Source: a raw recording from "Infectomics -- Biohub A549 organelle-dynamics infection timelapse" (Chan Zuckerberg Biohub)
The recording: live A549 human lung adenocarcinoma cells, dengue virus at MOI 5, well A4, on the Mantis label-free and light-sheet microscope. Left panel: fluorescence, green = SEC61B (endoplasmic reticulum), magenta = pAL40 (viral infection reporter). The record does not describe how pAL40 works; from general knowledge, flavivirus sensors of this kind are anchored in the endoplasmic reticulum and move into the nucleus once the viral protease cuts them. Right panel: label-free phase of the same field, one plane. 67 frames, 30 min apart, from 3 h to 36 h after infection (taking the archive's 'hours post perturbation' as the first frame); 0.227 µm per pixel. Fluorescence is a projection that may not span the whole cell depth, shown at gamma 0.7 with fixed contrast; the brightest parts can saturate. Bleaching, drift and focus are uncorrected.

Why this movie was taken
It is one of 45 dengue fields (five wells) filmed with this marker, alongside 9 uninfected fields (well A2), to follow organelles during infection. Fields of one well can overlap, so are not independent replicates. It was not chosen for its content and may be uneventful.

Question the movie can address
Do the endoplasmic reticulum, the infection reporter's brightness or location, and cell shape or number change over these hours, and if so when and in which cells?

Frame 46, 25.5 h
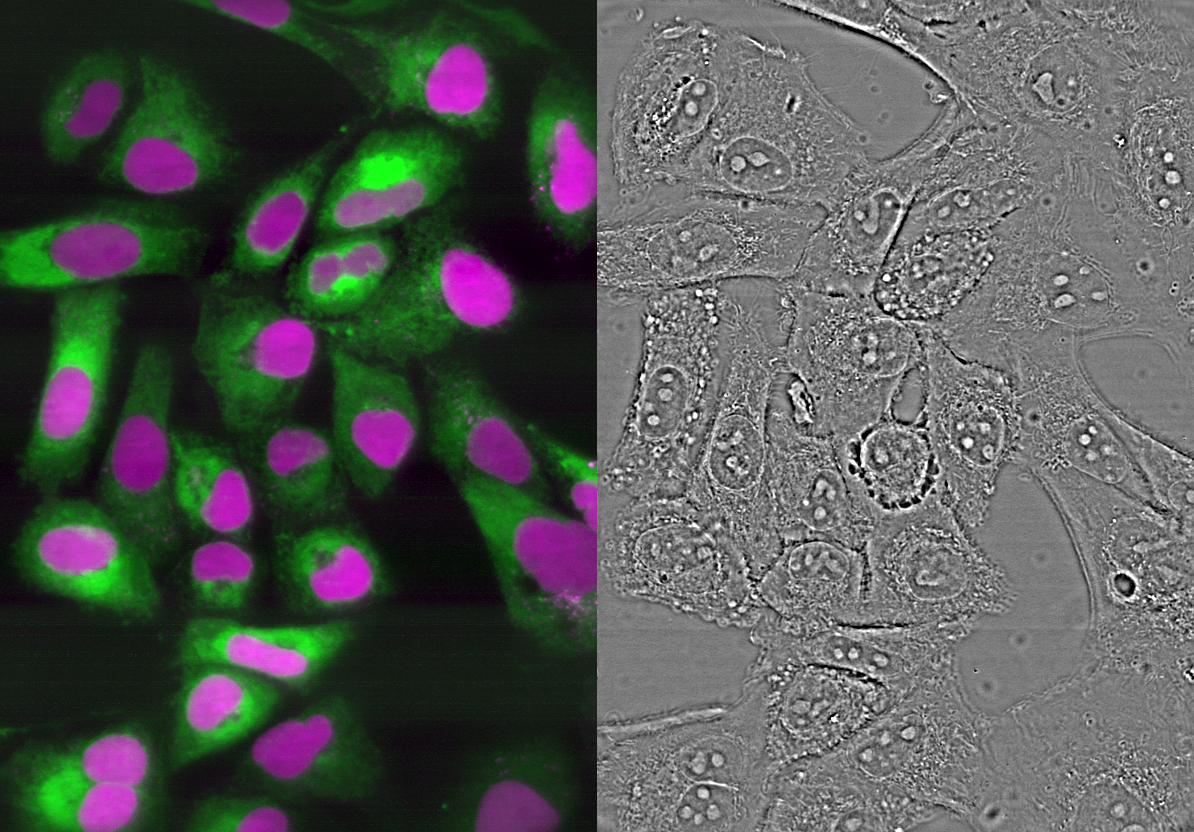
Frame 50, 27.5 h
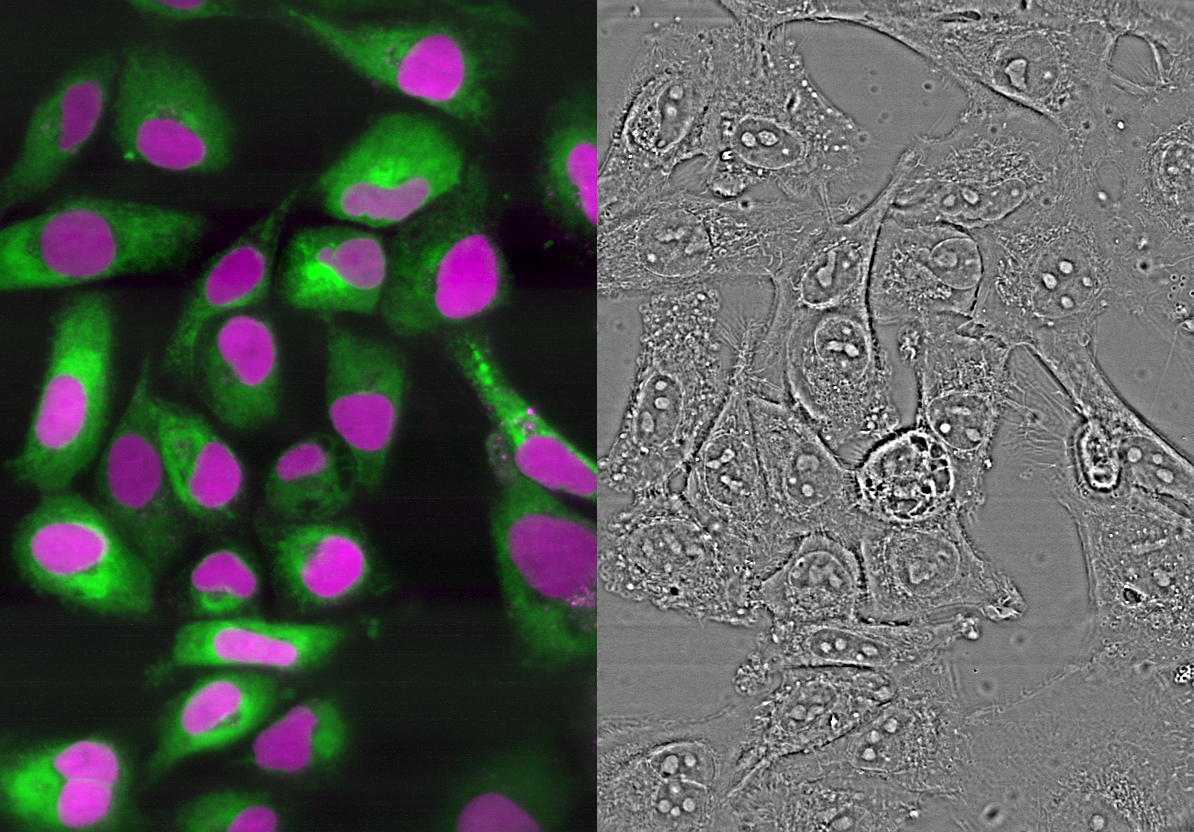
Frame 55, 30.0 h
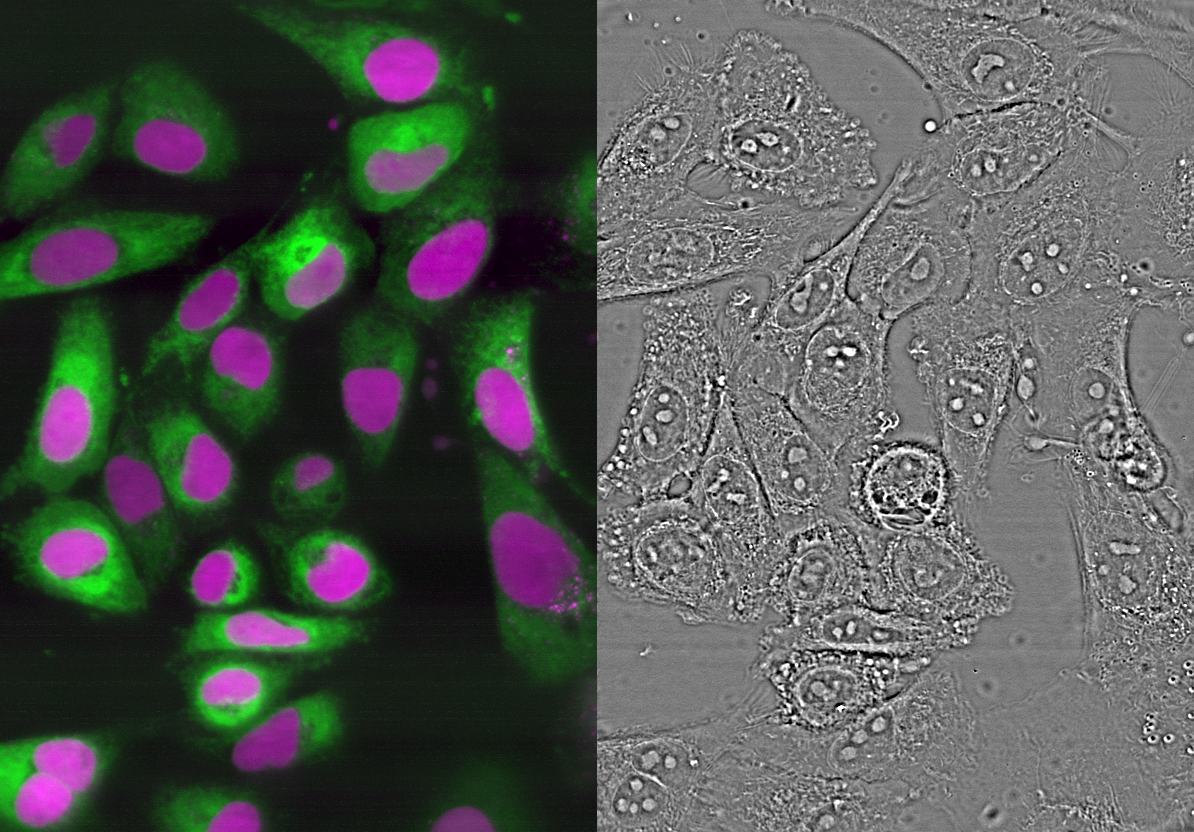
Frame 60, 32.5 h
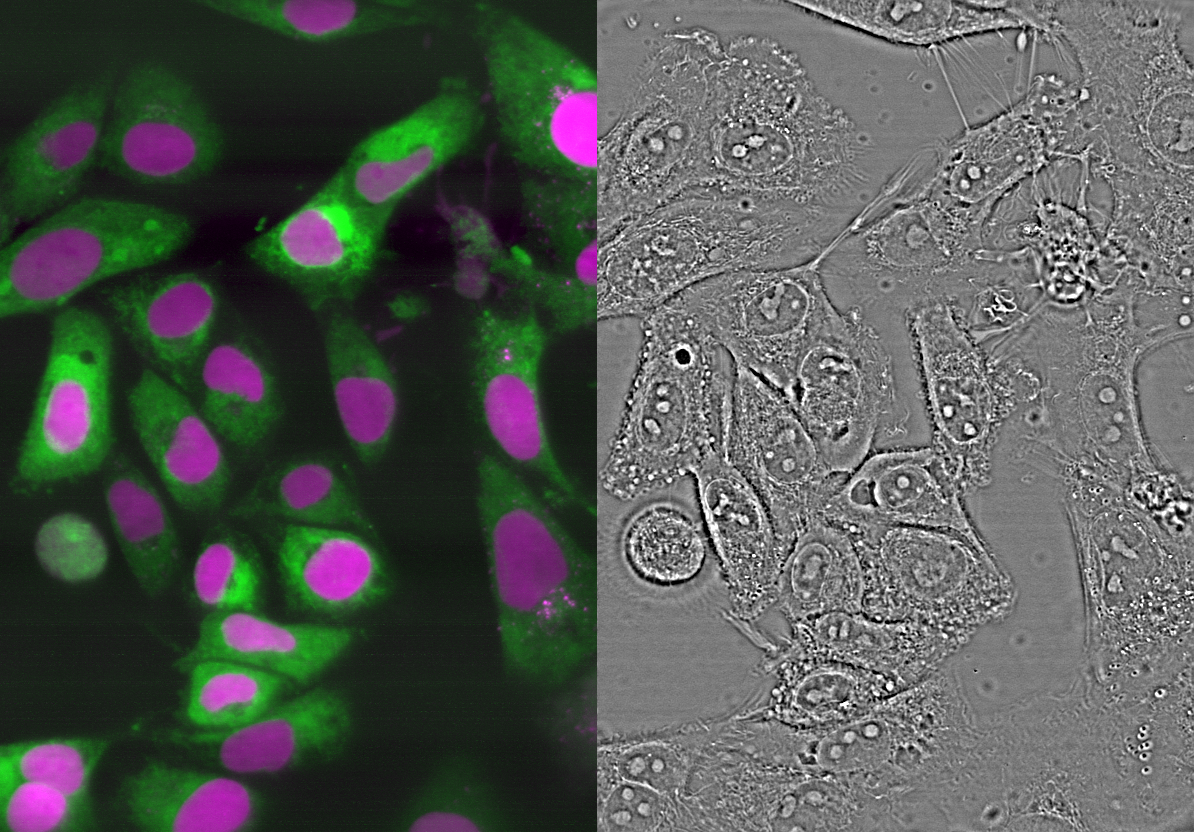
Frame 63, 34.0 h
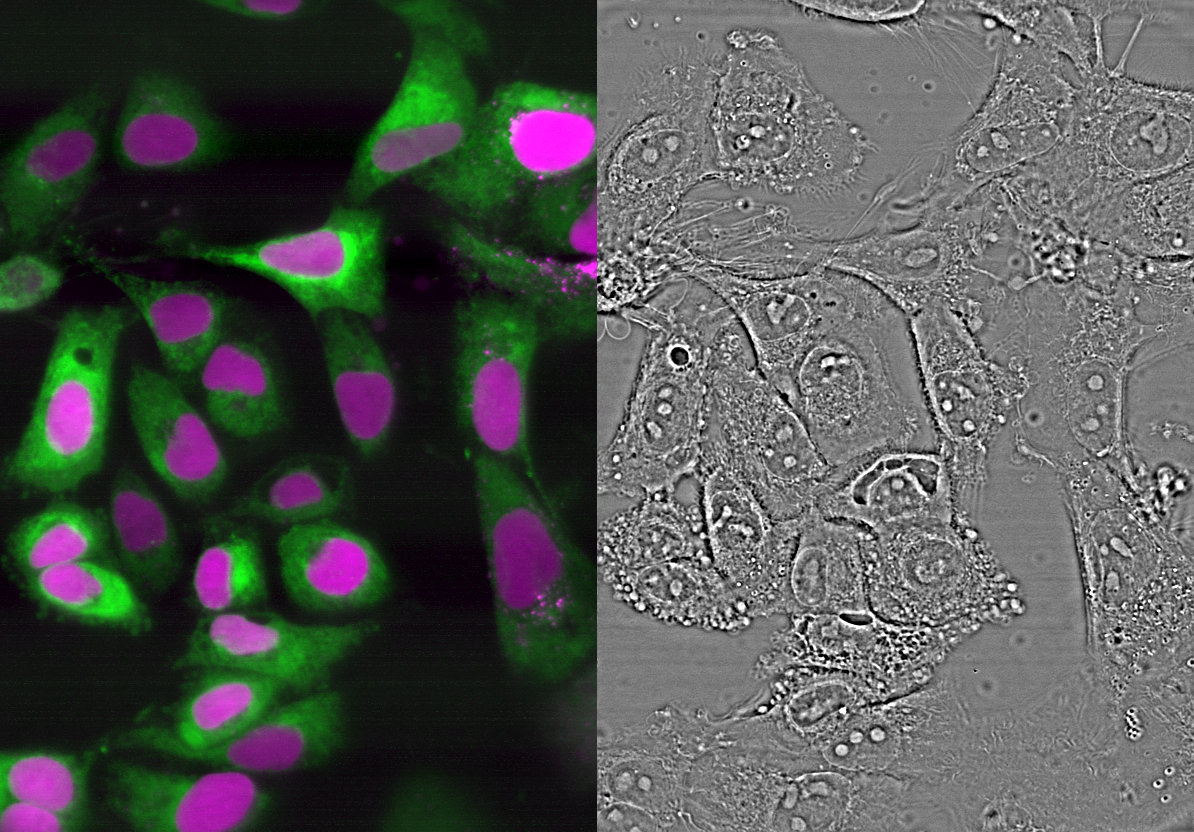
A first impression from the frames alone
Vacuolation is reversible and relapsing in a reporter-positive cell before its nucleus shrinks. A rim of phase-dark voids appears at 25.5 h and fills the cell by 26.5-27.5 h. The cell rounds, partly respreads with SEC61B back in its cytoplasm by 31-32.5 h, then relapses into wide crescent voids while its pAL40-positive nucleus shrinks to a small remnant by 36 h. ER-derived vacuolation is known for Zika, but a cycle of filling, clearing and relapse over about 10 h suggests swelling that cells can repair for a time (inference). The earlier notes found packed cells in infected fields and none in the uninfected fields examined. The compartment is unknown: ER lumen, macropinosomes or swollen endolysosomes.

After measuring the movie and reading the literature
Infected cells fill with voids, then clear
Late in dengue infection, four of nine lung-derived cells examined closely filled with clear bubble-like voids and lost nearly all of them within about one to three hours, while the originally reported cell emptied only partly before its voids grew again.

What cannot be settled here comes first. No marker identifies the voids, there is no 3D stack, and controls come from one well; mechanism and viral cause are untested.

The first reader saw a small reporter-positive cell fill with voids, empty, and refill while its nucleus shrank. The voids are real: absent at 25.0 h, a beaded ring at 25.5 h, packed and merging by 27.5 h, diminished at 31.5 h. Phase-dark area runs 13, 65, 22 and 65 µm² at 25, 28, 31.5 and 35 h, though edge shadows alone reached 41 before any void. Two voids at 31.5 h and a crescent at 32-32.5 h persist and enlarge, and the cell rounds and respreads meanwhile. This is partial remission and regrowth, not a proven relapse.

The nuclear claim fails. Projected nuclear area had fallen from 78 to 39 µm² by 24 h, before voids, rebounded to 96, then followed rounding and spreading.

Reversal is better supported in other cells. Of nine vacuolated cells followed in crops, four cleared by measurement, one in each of wells A4, B2, B4 and A3; one cleared by eye, two partly, one lasted for hours, and one was cut off by the end. They were selected, so this is no rate. The A3 cell's position held a dying cell soon after clearing, and B4's arc-shaped voids may be gaps between cells.

A detector of clustered voids fired in 11, 18, 22 and 16 frames of four infected movies and none of two opened uninfected ones. It also fires on dying cells and early in infected fields, and it fired in three frames of a further folder I did not open by name and that may be a control. The link to infection is an association.

Could the display make this? Shifts and sharpness exclude drift and refocus. The phase view is one plane, so a void leaving the plane could mimic clearing; three clearing cells stay flat, which makes this less likely without excluding it. The fluorescence projection can blur a thin ER rim. SEC61B is lower inside voids in 16 of 16 profiles; 11 show no nearby peak, but 5, from four of eight cells, do. ER lumen versus endocytic compartment is undecided.

The record mentions no vacuoles. A review presumes dengue vacuoles come from ER, and Zika vacuolation is called paraptosis-like. The nearest opened paper shows transient, ER-negative vacuoles with BK polyomavirus. Eight searches found no report of vacuolation reversing in single living dengue-infected cells. What remains new is that reversal, within one to three hours, in four cells.

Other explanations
1) Tilting, flattening or void moving out of the single phase plane (20% for the target, which rounds and respreads; 10% for the other four): three stay flat by eye, but no z-stack was available, so this is not excluded.
2) Gaps between overlapping or retracting cells, or cell-in-cell (20% for the target's late crescents, 35% for the B4 cell): arc shape at cell borders. Against: closed beads at onset in the target, neighbour, B2 and A3 cells.
3) ER-lumen dilation, paraptosis-like as in Zika (about 45%): 4 of 8 cells show a SEC61B rise near voids; against, 11 of 16 profiles and rapid reversal.
4) Virus-independent or light-induced vacuolation (15%): 0 of 2 opened uninfected fields, one well, and an uninspected third folder fired in 3 frames.
5) Uptake of debris from lysed neighbours, as in BK polyomavirus (10-20%): dying cells are common; not tested.
6) Vacuolation causes the nuclear shrinkage (15%): the nucleus shrank as much before any void.

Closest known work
NEAREST, PMC11581322 (opened, passages): BK polyomavirus causes transient vacuoles in kidney cells; present at 6 and 24 h, nearly gone at 48 h; Rab7/Lamp1/dextran positive, ER-lumen negative; early and late waves. Same: virus-linked and transient. Differs: DNA virus, very large inoculum for the early wave, hours to a day. Left as new: reversal within about 1-3 h followed in single living dengue-infected cells; the compartment is not shown to match.
PMC5342458 (opened, passages): review; separates transient from irreversible vacuolation; dengue and West Nile vacuoles presumably from ER, mechanism unknown; SV40 has both kinds. No dengue reversal in passages read.
PMC7508361 (opened, passages): Zika in human myoblasts, vacuolation with paraptosis-like death; cites Monel et al. 2017 (not opened). No reversal in passages read.
PMC9640912 (opened, keyword passages): live ER reporter in dengue; no hit for vacuoles or reversibility; closest method.
PMC11496782 (opened, passages): live phase contrast of Japanese encephalitis virus-infected Vero cells; no hit for 'vacuol'; results not read in full.
PMC10803372 (not opened, abstract): drug-induced PIKfyve-related vacuolation is rapid and reversible. PMC8121593 (not opened, abstract): vacuoles in monocytes of dengue-exposed blood.

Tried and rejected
Global dark-pixel area was rejected: edge shadows dominate. Tracking the target nucleus before about 15 h failed in some frames and is not used. The B4 cluster at 22-24 h was a few small dark vesicles in a binucleate cell, not packed vacuolation, and is not counted. Vacuoles causing nuclear shrinkage was rejected: the 24 h nuclear minimum precedes voids. My earlier lean to an endocytic compartment was withdrawn after counting the profiles (5 of 16 against).

